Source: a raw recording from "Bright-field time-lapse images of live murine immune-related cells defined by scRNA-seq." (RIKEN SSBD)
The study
The depositors filmed single live mouse cells in bright field, then isolated each with an automated cell picker and profiled it by single-cell RNA sequencing, which gave its type. One set covers three cell lines (T cell, leukemia, hematopoietic progenitor); the other, to which this movie belongs, covers primary peripheral blood mononuclear cells (CD4+ T, CD8+ T and B cells).

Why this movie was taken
It is one recording of many in a collection pairing live images with sequencing-defined cell type; it was not chosen for any event. It shows one primary CD8+ T cell. Nikon Ti2-E inverted microscope, 20x objective, one focal plane, greyscale transmitted light; no fluorescent reporter, and brightness is optical contrast that depends on focus. 30 frames, 1 min apart, 0 to 29 min. The field is a 32 x 32 µm crop, enlarged 4x (bicubic) from 100 x 100 px to 0.08 µm per pixel, with fixed contrast and no frames dropped or averaged. The crop appears re-centred on the cell in each frame (inferred), so travel across the dish cannot be read. No treatment, stimulus or control is recorded; medium, temperature and substrate are unknown.

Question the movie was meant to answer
None is stated for this movie; it can be asked what the cell's outline, size and internal texture look like over 29 min, and whether they change.

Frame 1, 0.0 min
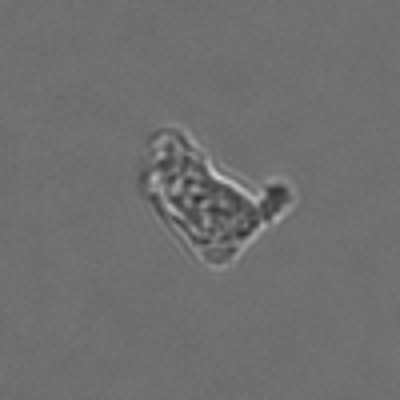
This is a single mouse CD8+ T cell, a blood lymphocyte whose type was assigned by sequencing after filming. Such a cell normally holds a large nucleus in a thin rim of cytoplasm, with a cortex of actin and myosin II under its membrane. Resting lymphocytes in suspension are nearly round, about 6 to 8 µm across. When they polarize, actin polymerization pushes out a front while myosin contraction squeezes the rear into a uropod, a shape they use to crawl and to scan other cells for antigen. With no stimulus or control recorded, the movie can only ask how this cell's shape and texture behave over half an hour.

The cell has already left the round state: its body is angular and elongated, roughly 10 to 11 µm long, and the whole cell spans 12 to 13 µm with its knob, so its cortex is bearing uneven forces, probably with some adhesion to the dish. A smooth, granule-free lobe at one corner looks like a thin actin-rich protrusion that excludes organelles. A dense knob about 3 µm long, joined by a slight neck, could be a uropod, a bleb or attached debris. Mottling through the body probably mixes nuclear chromatin with organelles, and no nuclear edge can be traced. One frame cannot show which end leads, or whether the cell is moving or stressed.

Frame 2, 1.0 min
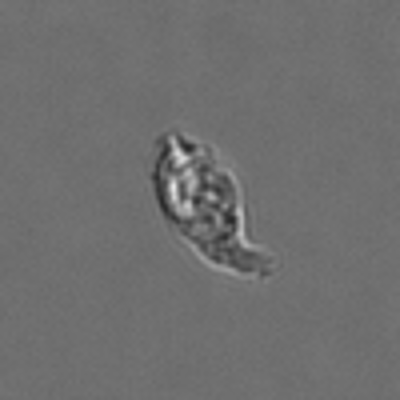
Within one minute the CD8+ T cell has rebuilt its outline from an angular, multi-cornered form into a rounded body about 7 µm wide that tapers into a single process, giving a total length of about 14 to 15 µm. Change this fast points to an active cortex, with actin assembly and actomyosin contraction redistributing cytoplasm, rather than a fixed or passively deformed cell.

The smooth corner lobe and the necked knob are no longer separate. Either the lobe withdrew while the knob's stalk broadened and swung, or the knob retracted while the lobe extended; a one-minute gap cannot decide. Attached debris now looks less likely for the knob, since no compact particle remains on the cell. The process is continuous with the body and granular at its base, which fits a uropod but also a pseudopod filling with cytoplasm. The body's stronger internal contrast probably means it has thickened or shifted in focus, so it does not show that organelles changed. Direction of travel remains unknown.

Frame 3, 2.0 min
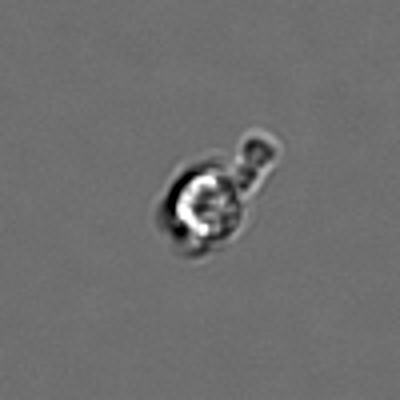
The CD8+ T cell has gathered most of its volume into a compact, nearly round body about 6 to 7 µm across, leaving a narrow process roughly 5 µm long with a constriction and a blunt knob at its tip. Rising cortical tension from myosin II, with weaker adhesion beneath the body, would probably produce this rounding. The body's edge shading is much stronger, and its edge contrast is opposite to that of the process. A simple focus shift of the whole field would probably alter both alike, so body and process probably lie at different heights, as if a taller body had partly lifted off the dish.

The process now points nearly at right angles to its earlier direction. Either the whole cell pivoted about a trailing attachment, or the old process retracted and another formed; the gap hides which. The sharp division between round body and knobbed stalk fits a uropod better than a broad, advancing pseudopod, but travel direction is still unread. A faint lobe on the opposite side could be a small new front or a bleb. The compact knob's return also weakens my earlier argument against attached debris.

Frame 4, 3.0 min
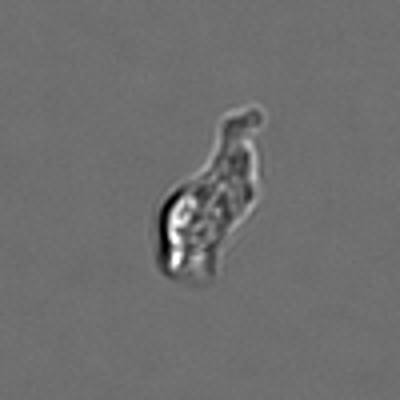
The CD8+ T cell has abandoned its rounded state and re-elongated to about 15 µm, so that rounding was a brief contraction, not a lasting loss of polarity. The narrow neck has opened into a broad, granular shoulder continuous with the body. Cortical tension probably fell there, letting cytoplasm and organelles spread toward the process; the body being pulled along the substrate could give the same shape. Strong edge shading remains along one flank, so part of the body may still be thick or raised.

Beyond the shoulder, the compact knob is replaced by a thin, hooked tail on roughly the same side as before. A tip that reshapes like this is more likely a pliable cell extension than attached debris. At the opposite end, where a faint lobe appeared a minute ago, the cell now carries a smooth, blunt, granule-poor lobe about 3 µm wide. This arrangement suits an actin-driven front opposite a uropod. However, the granular material near the tail could instead be filling an advancing pseudopod, so the leading end remains a guess.

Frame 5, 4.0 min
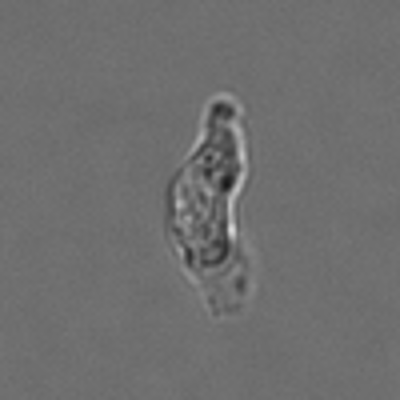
The CD8+ T cell has spread a thin sheet from the end where the smooth lobe sat a minute ago. This fits a lamellipodium pushed out by branching actin: about 4 µm long and wide, with far weaker contrast than the body and small dark spots near its margin that may be ruffles. The whole cell now spans about 18 µm, and its body has narrowed to about 5 to 6 µm and lost the strong edge shading, so it has probably flattened against the substrate, though focus may contribute.

At the opposite end the hooked tail has shortened into a blunt knob about 2 µm wide, as a contracting uropod would. The darkest granules lie between this knob and the mottled body, whose rounded end toward the sheet might be the nuclear edge. In crawling T cells generally, organelles collect behind the nucleus. This weakens my alternative that the granular shoulder was an advancing pseudopod, and makes the sheet the likelier front, but re-centring still hides actual travel.

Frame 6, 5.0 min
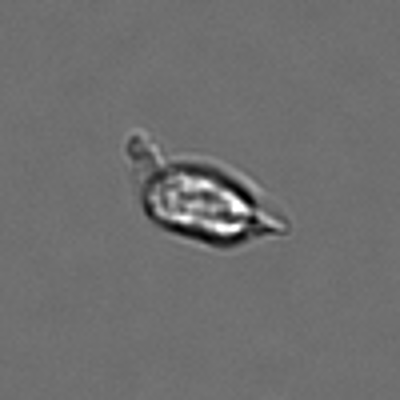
The CD8+ T cell has withdrawn its thin sheet and pulled most of its volume into a compact oval body about 9 to 10 µm long and 6 µm wide, shortening overall from about 18 to 15 µm. Actomyosin contraction with loss of adhesion under the sheet would probably do this. The strong edge shading returns, now around the whole body, while the knob keeps the opposite edge contrast. As at 2 min, this fits a thick body at a different height from its process, probably partly lifted, better than a focus shift of the whole field. So the spreading was brief, but two compact episodes do not establish a rhythm.

The cell keeps two unlike processes: a stalked knob nearly 2 µm wide and, at the opposite end, a pointed tip about 3 µm long. If the knob is the former uropod, the long axis has swung by roughly 60° and the tip is the collapsed sheet. However, the knob's stalk borders a faint veil that could be a thin new protrusion, with the tip as a tail. My front–rear assignment at 4 min is therefore less secure.

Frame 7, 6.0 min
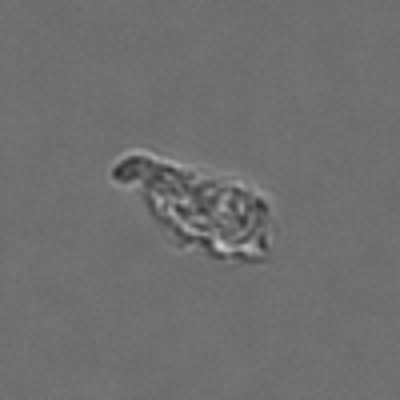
The CD8+ T cell has relaxed from its compact form and spread again, with total length almost unchanged near 15 µm. Its strong edge shading has faded and its lower margin has become uneven, as expected if cortical tension fell and the body flattened onto the substrate, though a focus shift could do part of this. Compact and spread states have now alternated more than once, but irregularly.

The stalked knob has become a smooth, bent finger about 2 µm wide, broadly joined to the body; cytoplasm probably flowed into its neck. At the other end the pointed tip has been absorbed into a blunt, angular margin about 4 µm across. Just behind that margin, a curved border encloses a mottled area 4 to 5 µm wide, possibly the nucleus. A nucleus there, with granular cytoplasm toward the finger, would favour the finger as uropod, but its smooth, widening form also suits a new pseudopod. Polarity therefore remains unresolved.

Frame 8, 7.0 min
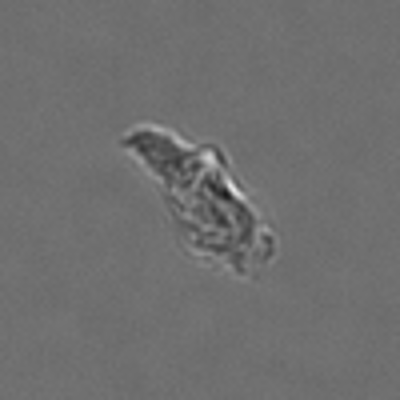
The CD8+ T cell is remodelling both ends at once while its length stays near 15 µm, so actin-driven protrusion may be competing at two sites instead of being confined to one front. The bent finger has become a broad wedge, about 3 to 4 µm wide, with fine, even texture and a pointed tip. That widening suits a filling pseudopod better than a contracting uropod, although a rear being stretched flat against a sticky tip could look similar.

At the opposite end, the blunt margin has split into a small curved lobe and a pointed projection with faint material between them, probably a thin, ruffling sheet or retraction remnants. A new rounded bump about 2 µm across on the flank could be a bleb or membrane fold. The brighter edge along this flank faces the same way as in several earlier frames although the cell has turned, so uneven illumination may explain it and it is poor evidence of a change in cell height. The curved border I suggested was nuclear can no longer be followed, which weakens its use for reading polarity.

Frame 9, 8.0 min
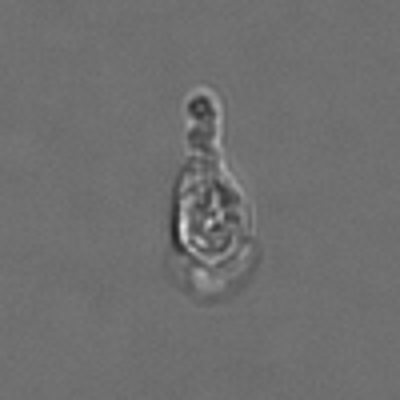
The CD8+ T cell has resolved the competition between its two ends into a single clear axis, a "hand-mirror" form about 17 µm long. From one end it spreads a thin, nearly organelle-free crescent, roughly 8 µm wide and 3 to 4 µm deep, fitting a lamellipodium driven by branching actin; brighter patches within it may be ruffles or folds. This sheet lies at the end that carried the small lobe and faint material a minute ago, so those were probably its beginnings.

At the other end, the broad wedge has apparently become a granular stalk about 2 to 2.5 µm wide, as myosin-driven squeezing of a uropod would produce. My 7 min reading of the wedge as a filling pseudopod now looks less likely, although a one-minute gap could hide replacement of one process by another. The body's sharp rounded border behind the sheet may follow the nucleus. As at 4 min, sheet-first polarity is favoured, but actual travel remains unread.

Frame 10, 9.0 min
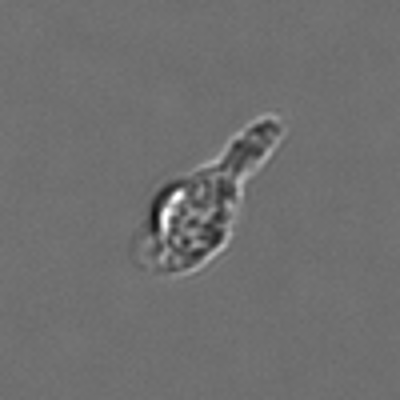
The CD8+ T cell has lost most of its thin sheet within a minute but kept its stalk, so its presumed front is turning over faster than its presumed rear. Only a faint remnant of the crescent, about 2 to 3 µm across, persists at the end opposite the stalk. Actin disassembly and weakened adhesion could have pulled the sheet back, or the body could have flowed forward into it; re-centring hides which. In other T cells, local actomyosin recruitment retracts the lamellipodium within seconds before a change of direction (PMC8173256), so a one-minute loss is not unusual.

The stalk remains granular, about 6 µm long and 2.5 µm wide, while the long axis has swung by roughly 45°. Keeping this head-and-stalk arrangement through the turn suits a cell pivoting or steering with a stable uropod, though replacement of the stalk between frames is possible. The body's strongest shading lies on the flank facing the same way as in several earlier frames, so it need not mean local thickening beside the remnant. The rounded border I linked to the nucleus is no longer traceable, so it adds nothing to the polarity reading.

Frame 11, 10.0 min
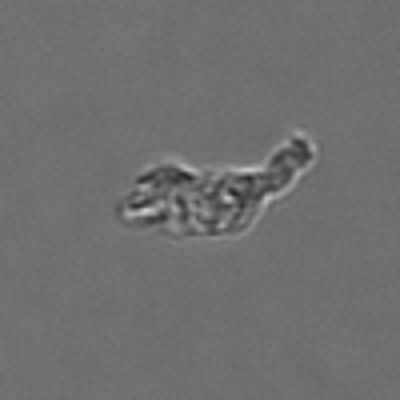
The CD8+ T cell has drawn its compact head out into a flatter, longer body, while overall length stays near 17 µm. The body has narrowed from about 6.5 to 5 µm and lost its strong flank shading, as expected if cortical tension eased and cytoplasm spread along the substrate, though focus may contribute.

At the presumed front, the faint sheet remnant has given way to a ridged, uneven margin with two blunt projections, the lower about 3 to 4 µm long. Actin is probably pushing out several small pseudopods or folding the membrane into ruffles; a crumpling, retracting edge could look similar.

The granular stalk persists but is shorter, nearer 5 µm, and more knobbed, which suits a contracting uropod. Its direction is almost unchanged while the body has swung by roughly 30 to 40°, bending the cell at the neck. This favours steering from the front over rigid pivoting, but travel remains hidden by re-centring.

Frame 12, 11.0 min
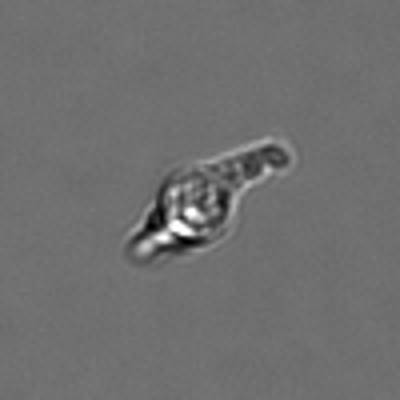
The CD8+ T cell has contracted its body again while keeping both ends extended: the flattened middle has gathered into a rounded form about 6 µm across, yet total length has fallen only slightly, to about 16 µm. Cortical actomyosin tension probably rose around the body, and the returning strong edge contrast fits a thicker cell. A rounded border within it may outline the nucleus.

At the presumed front, one smooth finger about 3 to 4 µm long has replaced the two blunt projections. Either the lower projection survived and swung while the other was absorbed, or both gave way to a new one. Its bright, lens-like core and dark edges match the strongly shaded part of the body, while the stalk shows the opposite contrast. The finger is therefore probably a thick process at a different height from the stalk, as if this end of the cell were lifted off the dish, and not a flat lamellipodium.

The granular stalk persists near 5 to 6 µm but has turned by roughly 25°, so the apparently fixed rear I used to favour front-led steering at 10 min did not stay fixed. Its persistence still suits a uropod.

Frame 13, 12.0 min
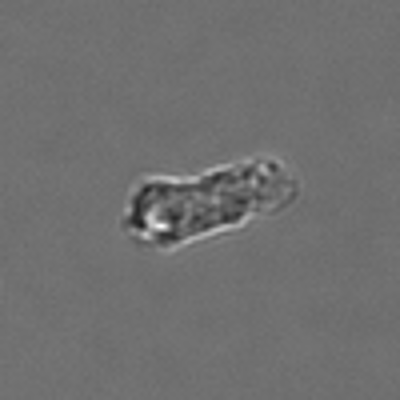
The CD8+ T cell has lost its head-and-stalk form: cytoplasm has apparently spread from the rounded body into the stalk, leaving a nearly even column about 4 to 5 µm wide and 14 µm long. Lower cortical tension at the neck would allow this, and the weaker internal contrast fits a flatter cell, though focus may contribute.

The end that carried the stalk now bears a faint, granule-poor lobe about 3 µm across, beside a few dark granules at the tip. It resembles the thin sheets seen earlier at the opposite end, so actin is probably protruding here, although a thin bleb or stretched rear membrane could look similar. At the other end, the smooth finger has shrunk to a small remnant on a blunt, strongly shaded margin, suggesting retraction or engulfment by the body.

My 11 min reading of the stalk as a lasting uropod is now weakened: either polarity is reversing or that end was already a pseudopod. Re-centring hides which end leads.

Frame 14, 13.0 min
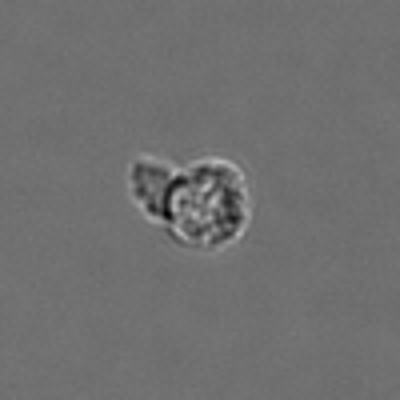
The CD8+ T cell has collapsed its column into a nearly round body about 7 µm across with one short wedge attached, cutting total length from about 14 to 10 µm, the shortest so far. A cell-wide rise in actomyosin tension with loss of adhesion would probably do this. As at 2 min, the cell rounds without losing all asymmetry. Unlike the compact bodies at 2, 5 and 11 min, however, this one has a bright margin and darker interior, the contrast the processes have shown throughout. Its height relative to the focal plane has probably changed, so this rounding is not simply a repeat of the earlier ones, although a focus shift could contribute.

The faint, granule-poor lobe at the former stalk end is gone, either withdrawn or filled by the body, so it gave no lasting new front. If the cell did not pivot, the wedge lies at the opposite, formerly blunt end. About 3 µm long and 4 µm wide, with a few dark granules, it could be a pseudopod regrowing there or the old end left as a broad rear after polarity reversal.

A sharp dark arc separates wedge from body, probably a thick, steep body margin beside a flatter lobe. A nuclear edge or constricting cortex could look similar.

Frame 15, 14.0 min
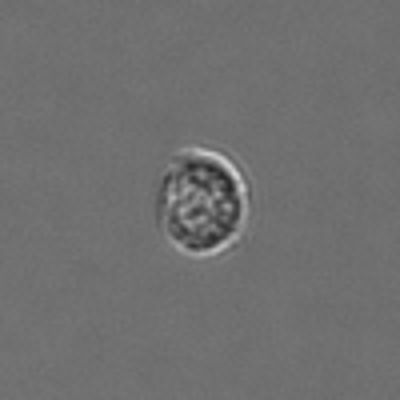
The CD8+ T cell has lost its last process and become a smooth oval about 7 by 9 µm, the first frame without a distinct protrusion. Front and rear are no longer distinguishable in outline, so the contraction that began by 13 min has apparently run further than at 2 min, probably through cortical actomyosin tension pulling the weakly attached wedge into the body. The wedge could instead be folded above or below the body, hidden along the line of sight; a thin shaded strip on that flank may be its remnant.

The sharp arc vanished along with the wedge, which favours a steep boundary between body and lobe over a nuclear edge. Coarse mottling now fills the cell, with darker material mostly toward the periphery, but no nuclear border can be traced. The cell shows no blebs, fragments or marked shrinkage that would suggest death. One frame cannot tell a pause before repolarization from detachment or stress.

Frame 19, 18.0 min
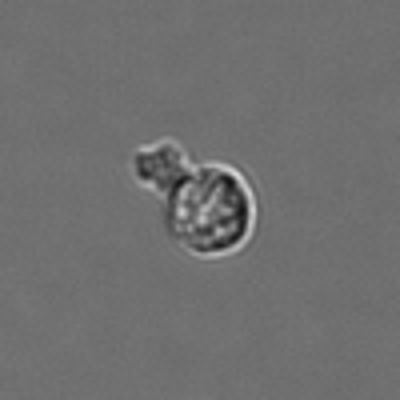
The CD8+ T cell stayed rounded for at least three minutes, its longest compact phase so far, then broke symmetry again between 17 and 18 min. While round, it kept an uneven, shifting margin on the flank where I suspected a wedge remnant at 14 min, so some local cortical activity or folded membrane probably persisted there. From about this side it now extends a lobed process about 4 µm long and 3 µm wide, while the body remains about 7 to 8 µm across.

Cytoplasm pushed by cortical pressure through a weakened patch, followed by actin assembly, could produce so fast an outgrowth. Its granular interior and several blunt corners suit a filling pseudopod better than a fresh, clear bleb. A uropod unfolding from above or below the body remains possible, so polarity is unresolved.

A dark line again marks the process base, but it is weaker than at 13 min and the free margin on the far side is as dark or darker, so it says little about how steep the body is. One process shows that the rounded cell can still change shape; it does not show that a front and rear have returned.

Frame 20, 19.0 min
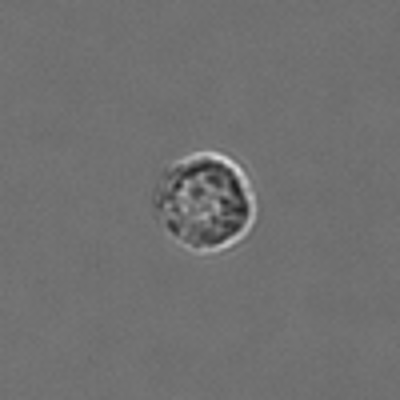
The CD8+ T cell has taken back its new process within a minute and is round again, about 7.5 by 8 µm, so the symmetry break at 18 min did not last. Actomyosin contraction, with little adhesion to hold the process out, would probably draw its cytoplasm into the body. The cell's projected area falls by nearly a fifth, back to what it was before the process appeared. Any returned volume must therefore have gone into height, or the process is now hidden along the line of sight.

The flank that bore the process remains the irregular side: its bright rim is broken, and a few small dark spots and a faint fringe lie at the margin. These could be residual membrane folds or a process now tucked above or below the body. A loosely attached cell rolling could therefore hide and reveal a lasting uropod, without true growth and retraction. The rounding is interruptible, but recovery of stable polarity is not shown.

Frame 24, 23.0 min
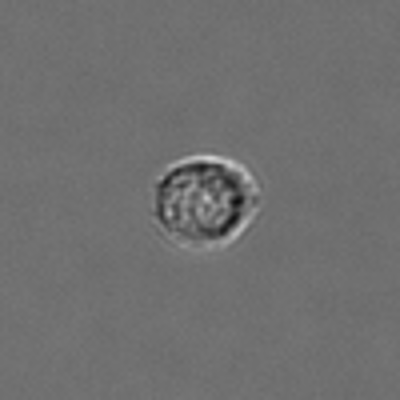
The CD8+ T cell stays compact for four more minutes, but its cortex is not at rest: it makes small, short-lived edge features at changing places without building a lasting front or rear. At 20 min its outline is angular, with a faint, dark-spotted fringe at one edge; at 21 min it is a smooth oval. By 22 min a shallow crescent about 1 µm deep borders the formerly irregular flank, and at 23 min that flank is smoother while a pointed tip of about 1 µm stands on the opposite side.

Local actin bursts or small blebs, held short by cortical tension and poor adhesion, could do this. A loosely attached cell rolling could instead carry one fold or tucked process around its edge, which one focal plane cannot exclude. The shift of sides weakens my 18–19 min view of one persistently active flank.

The body remains about 8 to 9 µm long with no fragmentation or steady shrinkage, so death is not indicated.

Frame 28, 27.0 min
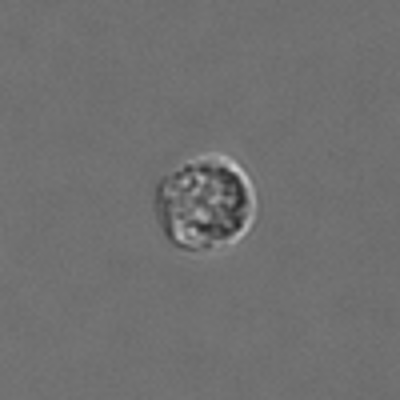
The CD8+ T cell remains compact, about 8 µm across, and keeps reshaping its edge without restoring a front and rear. The pointed tip seen at 23 min was gone by 24 min, its flank flattened instead, so it did not seed a lasting protrusion. Actomyosin probably pulled it in faster than actin could extend it. The outline then became angular at 25 min, developed a shallow notch beside a low bulge on the opposite flank at 26 min, and is nearly round again by 27 min, with a faint shoulder persisting on that flank.

These changing corners suit uneven cortical tension or small membrane folds, although a loosely attached, irregular cell rolling could present different edges. The interior stays darker toward the former tip's side, but that same side has been darker in nearly every frame since the cell rounded, while its edge features moved from flank to flank. Uneven illumination explains this better than clustered organelles, so it cannot show whether the cell has rolled. The size holds without blebbing or fragmentation, so compactness alone does not indicate death.

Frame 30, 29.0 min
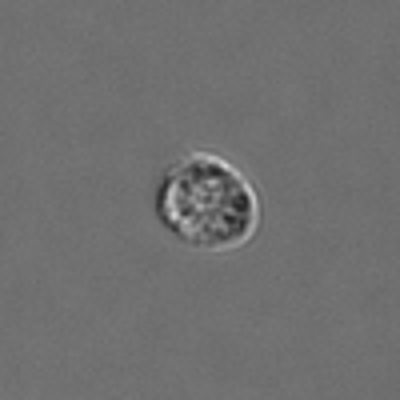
The CD8+ T cell ends the recording compact, still deforming its edge but building no front or rear. At 28 min it is slightly oval, with a thin border less than 1 µm deep along the flank that carried the shoulder and a small, dark-spotted irregularity on the opposite rim. By 29 min both have smoothed into a blunt, angular outline about 8 µm across. Local cortical tension and small membrane folds could produce this, as could slight rolling.

The coarse internal mottling is rearranged from one minute to the next: while the cell is round, consecutive frames resemble each other no more than frames many minutes apart, even when one is rotated to match the other. Organelles may be moving, the cell may be turning out of plane, or the focal plane may be shifting. One-minute sampling cannot separate these or confirm rolling.

Overall, this cell was elongated and changeable for about 13 minutes, then mostly compact for 16, interrupted by one brief process at 18 min. Weaker adhesion or higher cortical tension probably underlies the switch; its trigger and reversibility remain unknown.

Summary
This mouse CD8+ T cell remodels its outline within minutes, probably by balancing actin-driven protrusion and adhesion against cortical actomyosin tension. From 0 to 12 min it was mostly elongated, reaching about 18 µm at 4 min, and it repeatedly alternated between spread forms and more compact, strongly shaded bodies (2, 5 and 11 min). In those compact episodes body and stalk had opposite edge contrast, so they probably lay at different heights, as if the body had partly lifted off the dish. It extended thin, granule-poor sheets at 4 and 8 min, which fit lamellipodia but had largely or wholly collapsed a minute later. A granular stalk opposite the sheet persisted from 8 to 11 min and resembled a uropod, until the cell became an even column at 12 min, with a faint lobe at the former stalk end. Front and rear were therefore never secure.

At 13 min the cell contracted to about 10 µm, and by 14 min it was a smooth oval. It then stayed compact, about 7 to 9 µm across, apart from one lobed process at 18 min that was gone by 19 min. This late round body had the opposite edge contrast to the compact bodies at 2, 5 and 11 min, so it probably sat at a different height relative to the focal plane. Small edge deformations continued to 29 min, without fragmentation or steady shrinkage that would suggest death.

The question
The movie answers the question partly. It shows clearly that the outline and projected size change: the cell is angular at 0 min, compact with two unlike processes at 5 min, bent and stalked at 10 min, and nearly round at 14 and 29 min. Its length roughly halves between 4 and 14 min, and its projected area is on average more than a quarter lower after 14 min than before 13 min, but volume is unknown because height was not measured.

Texture is answered less well. Mottling is visible throughout, but while the cell is round its pattern is not recognizably kept from one minute to the next. Edge shading depends on focus as well as thickness: a B cell in the same collection that stayed nearly round reversed its edge contrast completely. A fixed side-to-side shading also darkens one side of this cell. Organelle movement, rolling and a nuclear edge therefore cannot be established. Re-centring hides travel, and with no control or recorded stimulus the cause of rounding remains open.

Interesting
1. The cell switched from changeable elongation to lasting compactness at 13 to 14 min. The change in shape is certain; its cause is not. It could reflect lost adhesion, higher myosin activity or imaging stress. Rounding need not be terminal: another CD8+ T cell in the collection rounded and re-extended repeatedly within its half hour, and human naive T cells on ICAM-1 adhere only intermittently (PMC10562802). Varying light dose and substrate coating, with interference reflection imaging of contact and a myosin inhibitor, would separate the causes.

2. The stalk outlasted the opposite sheet, which largely collapsed between 8 and 9 min. The two ends may have differently stable cortices, as expected of a uropod and lamellipodium; in other T cells the lamellipodium can retract within seconds when the cell changes direction (PMC8173256). I have low to moderate confidence, since a stalk could be replaced between frames. Filming every few seconds with F-actin and myosin reporters, without re-centring, would test this and show which end leads.

3. The round cell still deformed its edge and made one short-lived process at 18 min. This could be failed repolarization, or rolling that exposed a tucked uropod; my confidence in either is low. Fast three-dimensional imaging with membrane and nuclear labels would distinguish them, and would also test whether the body really lifts off the dish at 2, 5 and 11 min.

